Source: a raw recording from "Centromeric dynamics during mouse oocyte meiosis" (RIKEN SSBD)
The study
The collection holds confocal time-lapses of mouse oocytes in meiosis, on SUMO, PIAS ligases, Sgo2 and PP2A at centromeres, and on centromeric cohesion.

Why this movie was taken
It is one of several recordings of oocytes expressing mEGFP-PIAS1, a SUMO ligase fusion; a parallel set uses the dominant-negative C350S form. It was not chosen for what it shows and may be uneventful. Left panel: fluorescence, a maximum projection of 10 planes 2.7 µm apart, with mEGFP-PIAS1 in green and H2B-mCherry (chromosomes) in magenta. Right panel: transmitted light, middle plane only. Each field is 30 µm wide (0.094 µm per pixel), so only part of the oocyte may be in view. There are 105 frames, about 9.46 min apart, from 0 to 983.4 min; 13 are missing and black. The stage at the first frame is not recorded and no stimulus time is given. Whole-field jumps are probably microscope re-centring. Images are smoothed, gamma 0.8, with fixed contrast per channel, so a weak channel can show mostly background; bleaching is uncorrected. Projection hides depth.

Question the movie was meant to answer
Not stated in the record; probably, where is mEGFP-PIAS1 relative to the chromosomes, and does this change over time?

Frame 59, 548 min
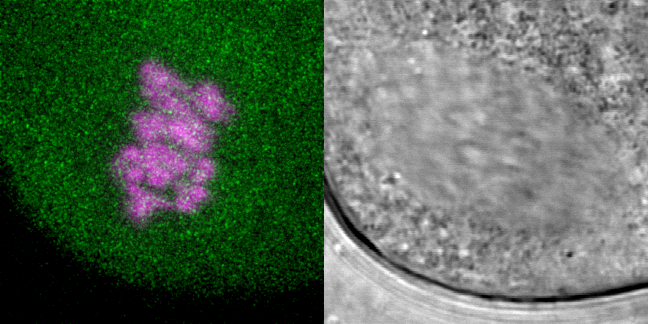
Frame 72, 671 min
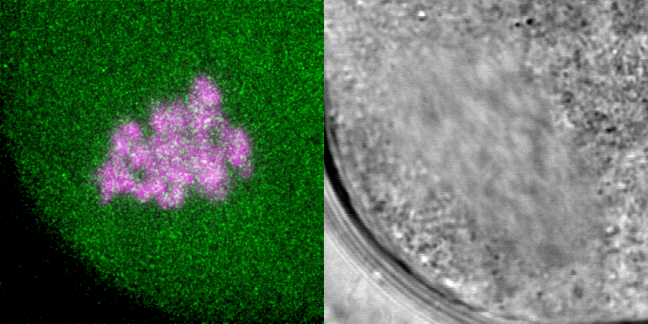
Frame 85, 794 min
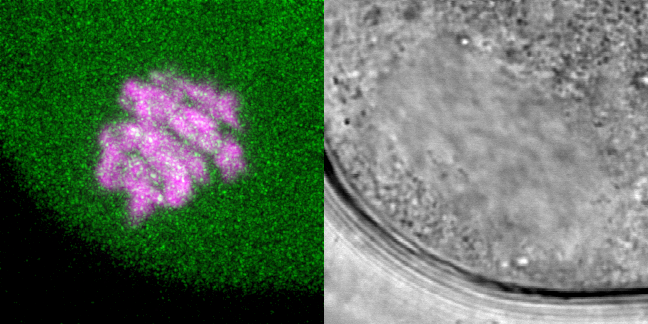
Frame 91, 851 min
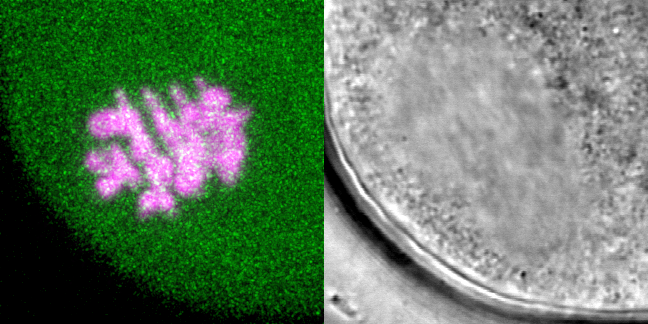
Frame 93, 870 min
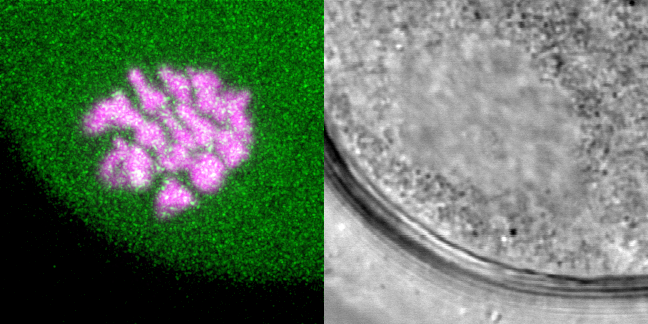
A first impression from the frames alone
PIAS1 gathers on bivalents late in meiosis I and stays when the bivalents spread apart again. Seen: earlier notes put the signal over chromatin at about a quarter above cytoplasm until roughly 540 min, then about 1.5-fold by 709 min and about 1.4-fold at the end. The obvious artefact is that a maximum projection of crowded bivalents inflates the signal. Two spread-out states argue against this: bivalents are well separated at 265-312 and 473 min and again at 955-983 min, yet only the late state is clearly whitened by PIAS1. Earlier notes also found no such excess in two C350S siblings with similarly bright chromosomes. Inference: recruitment may depend on time, expression level or an intact ligase domain. The rise begins about when the bivalents first form a band, so it could follow stable spindle attachment, or simply rising protein.

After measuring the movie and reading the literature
PIAS1, not its C350S mutant, enriches on chromosomes
In all four filmed mouse oocytes carrying a glowing copy of the SUMO ligase PIAS1 the protein was richer on the chromosomes than around them, and in neither of two oocytes carrying the C350S mutant was a clear build-up seen; the rise late in the original movie is small once measured locally.

The decisive test, single-plane PIAS1 ratios, cannot be run: only maximum projections are available. Late isolated bivalents in L5 are also too few (n=2, reading 1.31 and 1.46, against 1.29 early).

PIAS1 is a SUMO ligase thought to act near oocyte centromeres as meiosis I ends. Does it gather on bivalents late in meiosis I in oocyte L5 and stay when they spread?

The late enrichment is seen. Green alone outlines the chromosomes from about frame 60 and fits separate bivalents at the end. The chromatin/ring ratio goes from about 1.2 to 1.6 and is 1.55 in the last frames; against gaps between re-spread bivalents it is 1.47-1.49. Bleed-through cannot explain it, as excess per unit mCherry rises eightfold. Projection of crowded chromosomes alone gives about 1.0 in C350S oocyte L26.

The timing was overstated. Against gaps, the ratio is already 1.28-1.38 from 160 to about 640 min, then 1.40-1.49. Cytoplasmic fusion protein rises eight- to ninefold. The last 10% is within what projection noise and clipping could produce. Against the early enrichment, outer rings restricted to bright cytoplasm give 0.65-0.88. There is no step when the band forms, so attachment as a trigger is unsupported.

Late enrichment occurs in 4 of 4 wild-type oocytes and 0 of 2 C350S oocytes (P = 0.07). Only one C350S oocyte, L26, is roughly brightness-matched, by a crude noise proxy, and L24 gave one contrary ring value of 1.09. A rise by local reference is clear in L7 (1.33 to 1.80) and marginal in L5. L13 and L15 rise before anaphase only by outer ring, which crowding may inflate; their gap test was not run. Both then show bright spots at or after anaphase.

Best reading: these oocytes hold PIAS1 on bivalents at a modest, roughly constant ratio that rising expression makes visible, with a real further gain in L7 and possibly L5, and a separate post-anaphase increase in L13 and L15. Cause, ligase dependence as such, SUMO binding, and endogenous PIAS1 are untested.

The nearest opened paper, PMC6826278, shows a PIASy ligase mutant failing to co-localise with SUMO in mouse zygotes and cites Ding 2018 for kinetochore-like PIAS at metaphase II. Ding 2018, the probable source, could not be opened; its Fig. S2C probably compares these two forms. Possibly new is only the gradual loading without anaphase, which rests on one clear movie.

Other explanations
1) Crowding/projection makes the whole excess: 5%. Crowded C350S chromosomes give 0.97-1.02, and L5 keeps 1.47-1.49 when re-spread. Projection can still inflate the outer-ring trend in L5, L13 and L15. 2) mCherry bleed-through: <3%; excess/mCherry changes 8-fold within L5. 3) Constant ratio plus rising expression: about 50% for all of L5, 15% for L7. 4) Projection noise and black clipping: a simulated fixed true ratio of 1.5 reads 1.07-1.22 without a hard clip and up to 1.46 with one, so it could make or hide the 10% change in L5; it is not calibrated to this detector, and L7's 1.33 to 1.80 is larger than most simulated drifts. 5) C350S under-expressed: 15-20%. Shot-noise proxy late: L24 3.7, L26 7.1, against L15 6.5, L13 9.0, L5 13.4, L7 14.5; L24 is not matched. Early L5 reads 1.29-1.37 at about 3-4 on the same proxy, which argues against this rival. 6) C350S disturbs the oocyte so that PIAS1 loss is secondary: not testable. 7) Stable attachment as trigger: no support; no step in the gap-referenced ratio when the band forms, and no loss on re-spreading.

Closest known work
Nearest opened: PMC6826278. Mouse PIASy: wild type nuclear and co-localised with SUMO, ligase mutant not co-localised and also cytoplasmic. Same: an intact ligase is needed for normal placement. Different: PIASy rather than PIAS1, interphase one-cell zygotes rather than meiotic bivalents. PMC5222697 (opened): worm GEI-17/PIAS on the mid-bivalent in metaphase I, then midzone, fading by late anaphase; same pre-anaphase presence on bivalents, different site and opposite anaphase behaviour. PMC4268692 (opened): GEI-17 on worm mitotic metaphase plates. PMC9194678 (opened): PML and SUMO around mouse MI/MII chromosomes, not PIAS. PMC8206635 (opened): review, SUMO2/3 centromeric in mouse MI/MII. PMC12436617 (opened): cites Ding 2018. Ding 2018: not opened. What is left as possibly new: a gradual increase on whole bivalents without anaphase (clear by local measure in L7 only) and its absence with C350S (0 of 2).

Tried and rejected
Outer-ring ratio alone: depends on ring choice (0.65-0.88 early in a check, about 1.17-1.2 early) and on spindle-region depletion, so gap and annulus references were added. Not run: gap-referenced series in L13 and L15; single-plane ratios (data absent); the two unopened C350S movies (five-movie limit). GV frames segment badly in mCherry. First noise simulation crashed, redone. Raw between-movie intensities rejected because contrast is set per movie; a shot-noise proxy was used, with large uncertainty. L24 after about frame 72 and L15 after about frame 86 show mostly polar-body-like chromatin; L15's fall to 1.2-1.3 there is therefore not scored, though it could also be read as PIAS1 loss. L13's ring values fluctuate (1.76 to 4.6) as other chromatin enters the ring.

